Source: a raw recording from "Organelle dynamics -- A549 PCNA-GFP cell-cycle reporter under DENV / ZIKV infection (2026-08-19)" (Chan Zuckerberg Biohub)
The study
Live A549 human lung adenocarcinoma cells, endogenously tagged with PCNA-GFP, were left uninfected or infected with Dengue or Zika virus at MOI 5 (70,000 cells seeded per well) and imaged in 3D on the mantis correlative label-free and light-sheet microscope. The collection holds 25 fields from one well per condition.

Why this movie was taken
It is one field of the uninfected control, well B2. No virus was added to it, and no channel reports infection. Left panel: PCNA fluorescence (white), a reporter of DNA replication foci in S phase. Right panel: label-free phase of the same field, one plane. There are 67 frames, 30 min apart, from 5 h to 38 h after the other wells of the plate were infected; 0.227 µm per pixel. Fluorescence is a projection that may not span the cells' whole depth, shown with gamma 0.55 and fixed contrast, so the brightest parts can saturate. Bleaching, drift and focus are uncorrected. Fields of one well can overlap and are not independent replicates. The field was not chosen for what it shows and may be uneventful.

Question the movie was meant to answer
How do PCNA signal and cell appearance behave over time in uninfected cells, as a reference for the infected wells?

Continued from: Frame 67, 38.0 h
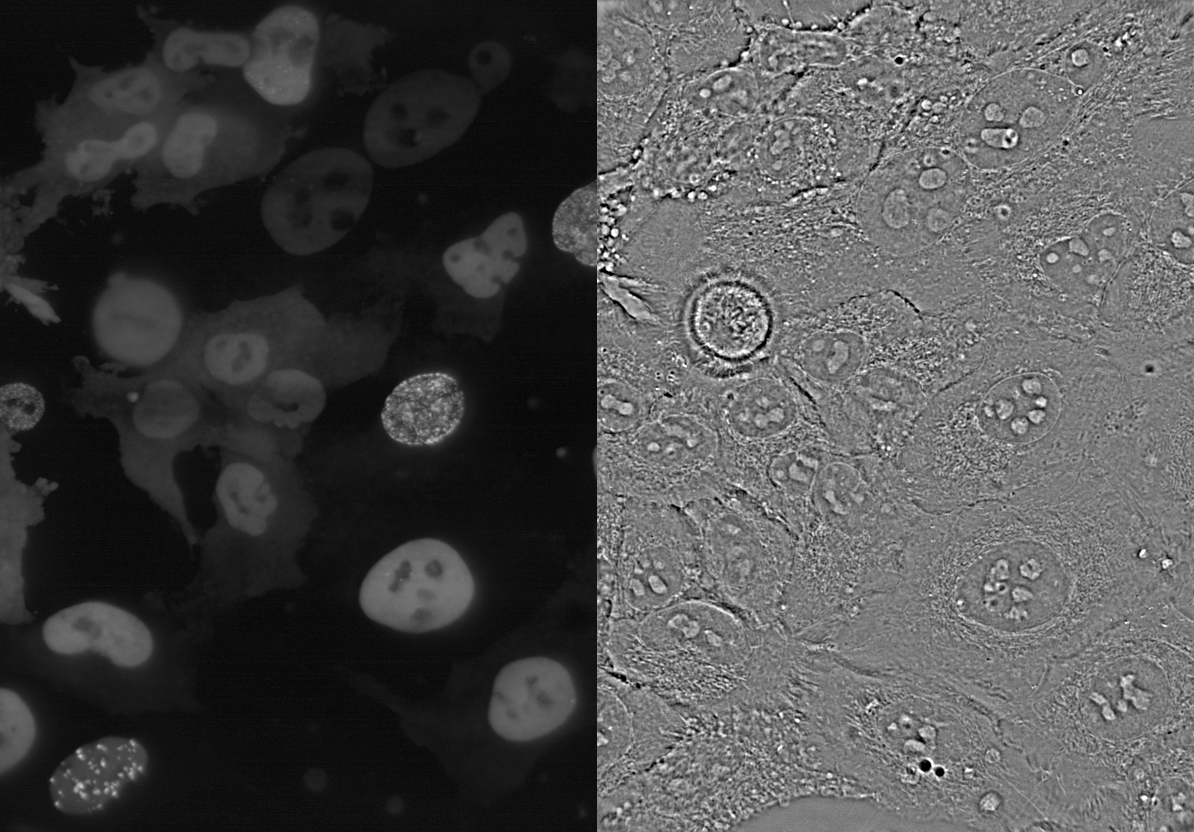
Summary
These A549 cells cycle asynchronously without virus, and PCNA marks where each one stands. The clamp is smooth around nucleoli in G1 and G2. It loads onto DNA as sparse bright foci at S entry, spreads into fine dense foci, gathers into fewer, larger clusters as late domains replicate, then usually unloads within about an hour. After envelope breakdown PCNA fills the rounded cell, and it re-enters the daughter nuclei gradually.

The left-centre cell finished S at 10.5 h and had daughters at 14.0 h. Both daughters entered S at 20.0 h; one was in metaphase at 38.0 h. The right-edge cell left S near 15.5 h and had divided by 21.0 h. The droplet-bearing cell entered S near 17.0 h. The next two left-centre cells finished S at about 27.5 and 29.0 h and divided at 33.5 and 32.5 h. A further wave of cells finished S from 32.5 h. The sheet filled in as daughters spread.

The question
The movie answers this partly. Uninfected cells pass through recognisable PCNA states: fine foci (21.0 h), late clusters (15.0 and 23.0 h), diffuse mitotic PCNA with smooth G2 nuclei nearby (32.0 h), and metaphase beside re-formed nuclei (38.0 h). In phase, they stay mostly flat with distinct nucleoli, rounding and blebbing around division, and replication and division continue to the end. S took about 12.5–20 h in ten cells followed from entry to exit (median near 15.5 h), G2 about 1.5–5 h in cells that divided, with some still waiting after 4–5.5 h, and G1 mostly 5–12 h, once about 18 h. Two other fields of this well gave similarly long S phases, so long S is not by itself a sign of infection here. Some lineage links are uncertain, some dividing cells lack PCNA signal, and bleaching is uncorrected. One field sets no population norm and cannot show a viral effect.

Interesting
1. S phase is long throughout the field. The droplet-bearing cell replicates from about 17.0 to 34.0 h, but this 17 h is ordinary here, whereas PCNA reporters in three other human lines gave mean S phases of 7.6–10.1 h (PMC6423720). A549 biology, culture conditions, the tag or replication stress from repeated illumination are possible; I am confident of the timing but not the cause. EdU pulses, γH2AX and wells imaged less often could test this.

2. Two large, dim upper-right nuclei show no S-phase foci or mitosis in 33 h. A small body with its own nucleolus lies beside one of them in phase by 28.5 h; a faint tag appears at that nucleus's tip from 29.5 h, and by 34.0 h PCNA fills the body, which stays tethered by a thin neck. It may be a micronucleus or nuclear bud, newly filled with PCNA or newly within the projection. The cell or cells may be binucleate, polyploid or senescent; I am moderately confident they are not cycling. Membrane, lamin and DNA staining, p21 and Ki-67 would help.

3. Several daughters have misshapen nuclei. One upper-left daughter of 26.5 h keeps a dumbbell nucleus to 38.0 h, and both bleb for more than 5 h. The right-edge cell spends about 2.5–3 h in mitosis, against roughly 1 h in others, and re-forms a many-lobed nucleus. A left-edge daughter of 15.5 h, also lobed, waits 18 h for S. Lobed nuclei occur in another control field too. Faulty segregation or sustained contractility is possible; the shapes are clear, their cause is not. Imaging chromatin, lamin and myosin, then inhibiting ROCK, could separate these.

